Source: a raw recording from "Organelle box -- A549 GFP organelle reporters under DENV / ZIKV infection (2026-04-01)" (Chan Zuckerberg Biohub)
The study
Live A549 human lung adenocarcinoma cells, each well carrying one GFP-tagged organelle marker, were imaged in 3D on a spinning-disk confocal every 6 h, uninfected or after Dengue or Zika virus was added. The collection allows organelles and cell shape to be compared between conditions.

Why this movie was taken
It is one field of many, from Zika well B6, and was not chosen for what it shows. Left panel: GFP-tagged TOMM20, marking the mitochondrial outer membrane, in grey. Right panel: label-free phase of the same field, one plane, reconstructed from brightfield. There are 4 frames, at 0, 6, 12 and 18 h after the first; filming began an unspecified few hours after virus was added, and the dose is not given. Scale 0.352 µm per pixel. GFP is a maximum projection that may not span the full cell depth, reduced in size and shown at gamma 0.7 with fixed contrast; the brightest parts can saturate. Bleaching, drift and focus are uncorrected. No channel shows which cells are infected, and cells can move, divide or detach unseen between frames.

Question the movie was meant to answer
In a Zika-exposed well, do the mitochondrial marker's distribution, form or brightness, and the cells' shape or number, change over 18 h, or do they stay the same?

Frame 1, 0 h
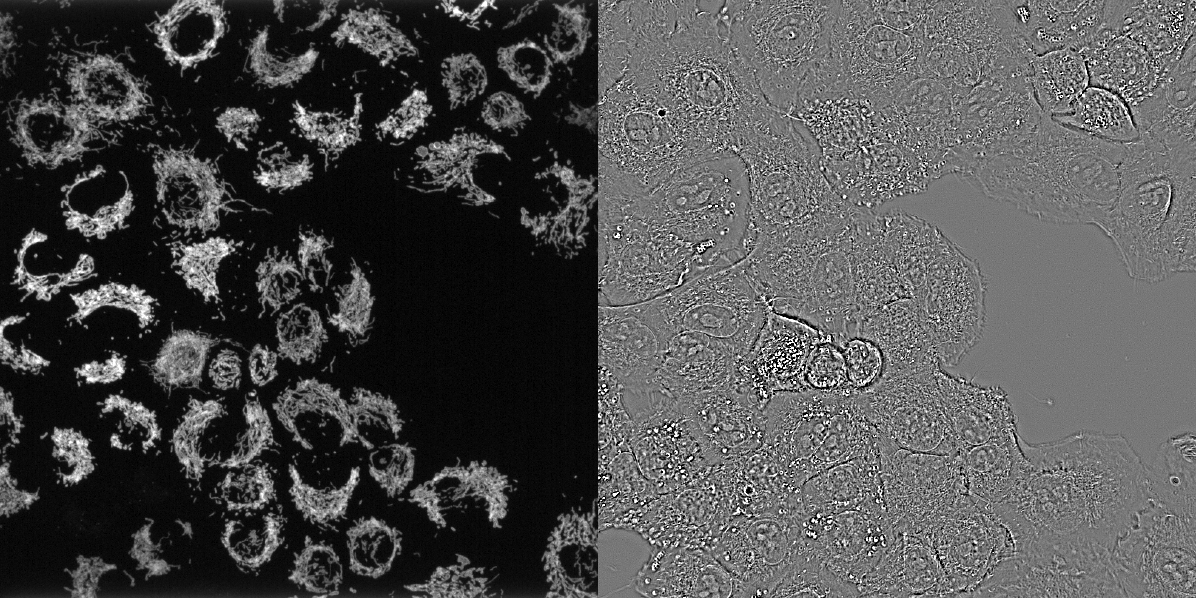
These A549 cells are lung epithelial tumour cells growing as a spread sheet, here with a free edge bordering bare substrate. Their mitochondria form a tubular network that fuses, divides and travels along microtubules. TOMM20, an outer-membrane receptor of the protein import machinery, reports where that network lies and its form, but not its membrane potential or respiration. Zika replicates its RNA in remodelled ER membrane, often beside the nucleus, and other studies report that infection changes mitochondrial shape and antiviral signalling from the mitochondrial surface. The experiment asks whether either the network or the cells change.

At this point, already some hours after virus was added, the sheet looks largely intact: most cells are flat, with visible nuclei and thin margins spread along the gap. Most mitochondria are still threadlike, so the network is not broadly fragmented. Several cells wrap them around the nucleus, while others gather them into a dense crescent on one side. The TOMM20-free bay inside these crescents is mostly the nucleus itself, since its outline and nucleoli fill the bay in phase; one-sided mitochondria are therefore no sign of swollen viral ER by themselves. A couple of cells near a second, smaller opening carry almost no TOMM20-GFP, so the marker does not show every cell. Two small, rounded neighbours with compact networks are probably recent daughters of a division, though rounding from stress is possible.

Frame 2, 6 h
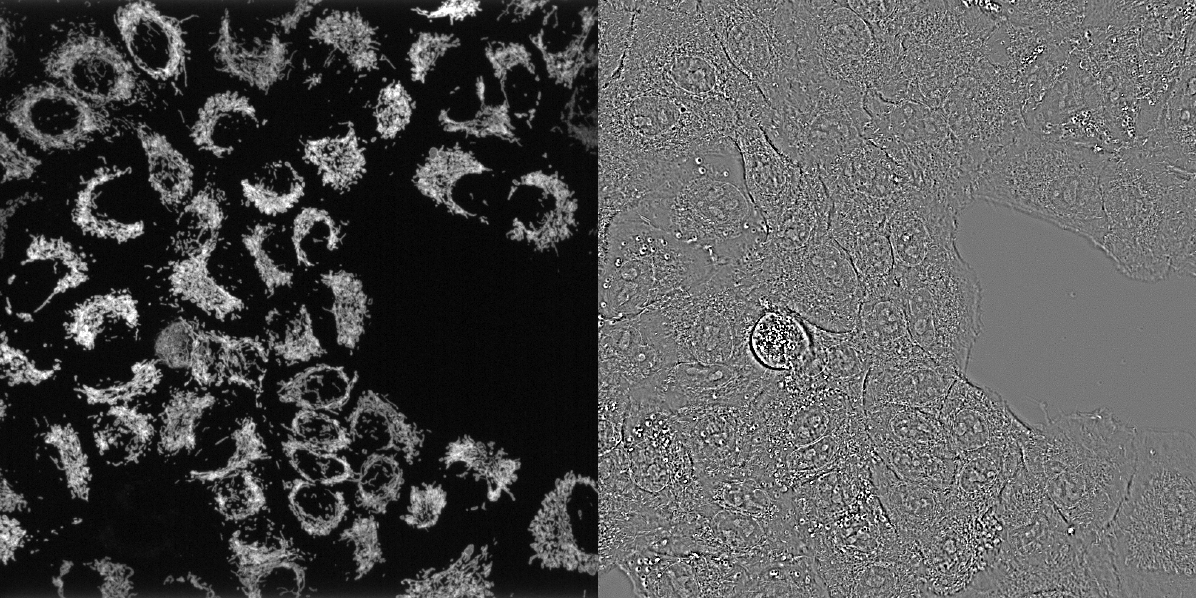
The sheet keeps rearranging and spreading rather than collapsing. The two small rounded cells are gone, and two open mitochondrial networks, each with a flat nucleus, now lie at their old position. They have probably flattened as daughters do after division, which favours that reading over stress. The compact cells near the upper edge also appear to have flattened, and neighbours have filled the notch at the gap's inner end; the bare area in view shrank from about 5,300 to 4,600 µm².

The angular, granular cell beside the presumed daughters has instead rounded into a refractile ball. Its TOMM20 was already hazy over the cell body at 0 h, but the threads that fringed its margin are gone and the haze is dimmer, as expected when a cell pulls in its thin edge. Its earlier granularity makes injury or early death likely, but mitotic rounding is possible, and blur from its height could hide a network. One such cell does not show a Zika effect.

Elsewhere, crescents persist around nuclei, and several networks look more like short rods than long threads. That may be modest fission, from infection, crowding or normal dynamics, though a focus shift could contribute; there is no general loss of TOMM20.

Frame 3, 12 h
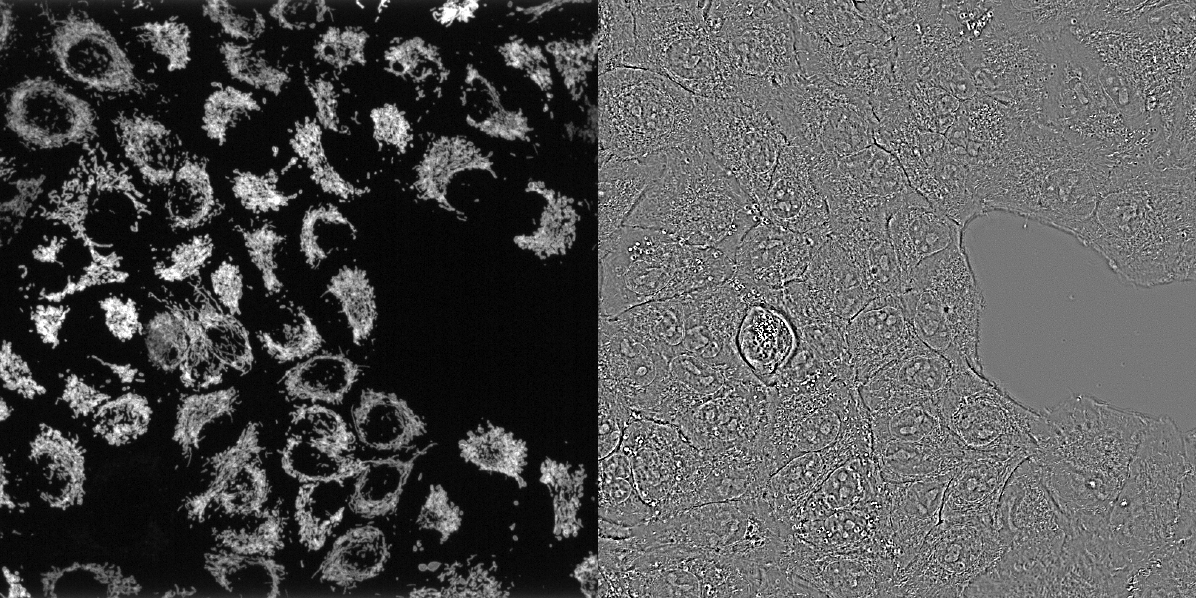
The cells now differ more in how they arrange their mitochondria, while the sheet itself stays intact. Several have drawn TOMM20 into compact clumps of short, thick rods at one side of the nucleus, perhaps through microtubule-motor transport, fission or crowding by neighbours. One upper-left cell instead spreads coarse, curled mitochondria, some apparently ring-like. Its TOMM20-free bay now holds a round, coarsely granular body without clear nucleoli, whereas the smooth nucleus seen there at 6 h had them. That could be a nucleus entering division, when mitochondria also fragment, or a remodelled membrane zone lying over the nucleus. The presumed daughters carry long, fine threads, so fragmentation is not general. Other studies report fragmentation with Zika in retinal epithelial cells but fusion in liver cells (PMC7381349), so neither form identifies infected cells here.

The refractile cell has neither flattened nor visibly divided, and it now looks lens-shaped. Still being rounded 6 h later makes ordinary mitosis less likely, since that usually lasts about an hour, but arrest or injury remains possible. Its TOMM20 is still mostly haze with a dark pocket, and some threads at its edge belong to the overlapping daughters, so whether its own mitochondria are intact cannot be told. The cells bordering the gap keep advancing: the bare area fell from about 4,600 to 3,800 µm², and the small second opening has closed, without obvious widespread detachment.

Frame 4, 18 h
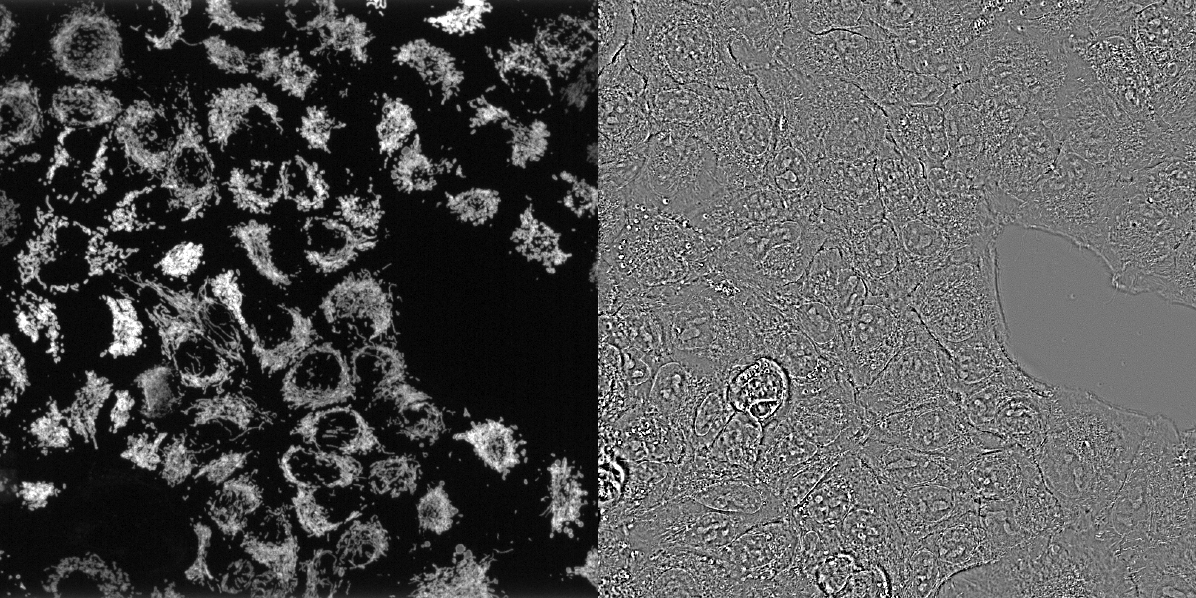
The sheet keeps advancing, so cells here still have working motility and adhesion: the gap in view has narrowed from about 3,800 to 2,800 µm², mainly from its inner end, probably through migration and spreading, helped by division. More labelled networks are packed into the field than at the start, so the population is growing rather than shrinking.

Mitochondrial differences have sharpened. Several cells on the side away from the gap carry coarse, separated rods and beads around nuclei and, in one, around a granular zone, suggesting fission outpacing fusion there. Others hold brighter, denser crescents and clumps; packing could raise projected TOMM20 without more protein. Yet the presumed daughters keep long threads, and other cells still ring their nuclei.

The refractile cell remains rounded, now with vacuole-like compartments, and its TOMM20 is smooth haze. Injury or death now looks likelier than mitosis. A new refractile cell at the left edge shows only faint, blurred TOMM20, so it too may be injured or lifted. At the lower edge two rounded cells lie side by side with open, threadlike networks, which looks more like a recent division. Form changed in a subset without broad TOMM20 or cell loss. Zika remodelling could produce this mixture, but an uninfected field gained small mitochondrial pieces to a similar extent, so crowding or normal variation could too.

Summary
A549 mitochondria form a network that fusion, fission and microtubule transport keep reshaping, while the cells crawl, spread and divide as a sheet. Zika remodels ER beside the nucleus, which could displace or fragment this network. At 0 h, already hours after virus was added, most cells were flat and held threadlike TOMM20 in rings or one-sided crescents around the nucleus. By 6 h two small rounded cells had probably flattened as daughters of a division, and a granular neighbour had become a refractile ball with hazy TOMM20. At 12 h more networks were compact clumps of short rods, yet the presumed daughters kept long threads. By 18 h several cells away from the gap carried coarse, separated rods and beads, others had bright, dense clumps, and rings persisted elsewhere. The refractile cell stayed round, so injury or death is likelier than mitosis. Meanwhile the sheet roughly halved the bare gap in view, from about 5,300 to 2,800 µm², and grew more crowded, so many cells kept adhesion, motility and probably division.

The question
Yes for amount and number, partly for form. Total TOMM20 signal in the field rose by about 30%, mostly because mitochondria covered about 20% more area; signal per mitochondrial area rose only about 10%, within reach of packing, cell height or focus. By a rough hand count, labelled networks went from about 50 to about 70, through division, movement into the field or both; a few cells carry almost no marker. Form and distribution changed in a subset, with more clumps and coarse fragments at 12 and 18 h, but field-wide the share of small pieces rose only from 12 to 14%. Most cells stayed flat, and a few became refractile.

An uninfected field of the same dataset also closed its gap, gained more total TOMM20 (about 55%), showed crescents around nuclei and gained small pieces (15 to 16%). These field-wide trends therefore look like growth and crowding rather than Zika. One control field cannot exclude a Zika effect in some cells, and no marker says which cells are infected.

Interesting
First, the coarse, separated mitochondria at 18 h lie in neighbouring cells away from the gap, and the bays of one or two cells there at 12 and 18 h hold a granular body rather than a smooth nucleus. This could be a local patch of infection, cells near division, crowding or shared ancestry. I am fairly sure of the form, but unsure of the cause. Staining for viral envelope or double-stranded RNA plus a DNA label, mapped against fragmentation and density across many fields, would test this.

Second, the refractile cell's TOMM20 was hazy from the start, and by 18 h its body looked vacuolated. Zika causes vacuolating, paraptosis-like death in HeLa cells, fibroblasts and astrocytes (PMC9555206), but wild-type A549 cells showed no virus-induced death after six days at low doses in one study (PMC7349056). Another field of this Zika well has flat cells filled with large vacuoles among dotted mitochondria, a pattern not seen here. Confidence in injury is moderate, in mechanism low. Frequent imaging with membrane-integrity and caspase dyes, plus an ER marker, would help.

Third, crescents were common from 0 h. Their bays mostly hold the nucleus, and uninfected cells show the same, so the crescent alone is not an infection sign. Whether infection makes mitochondria more one-sided is open; measuring their offset from a labelled nucleus in exposed and uninfected cells would tell.

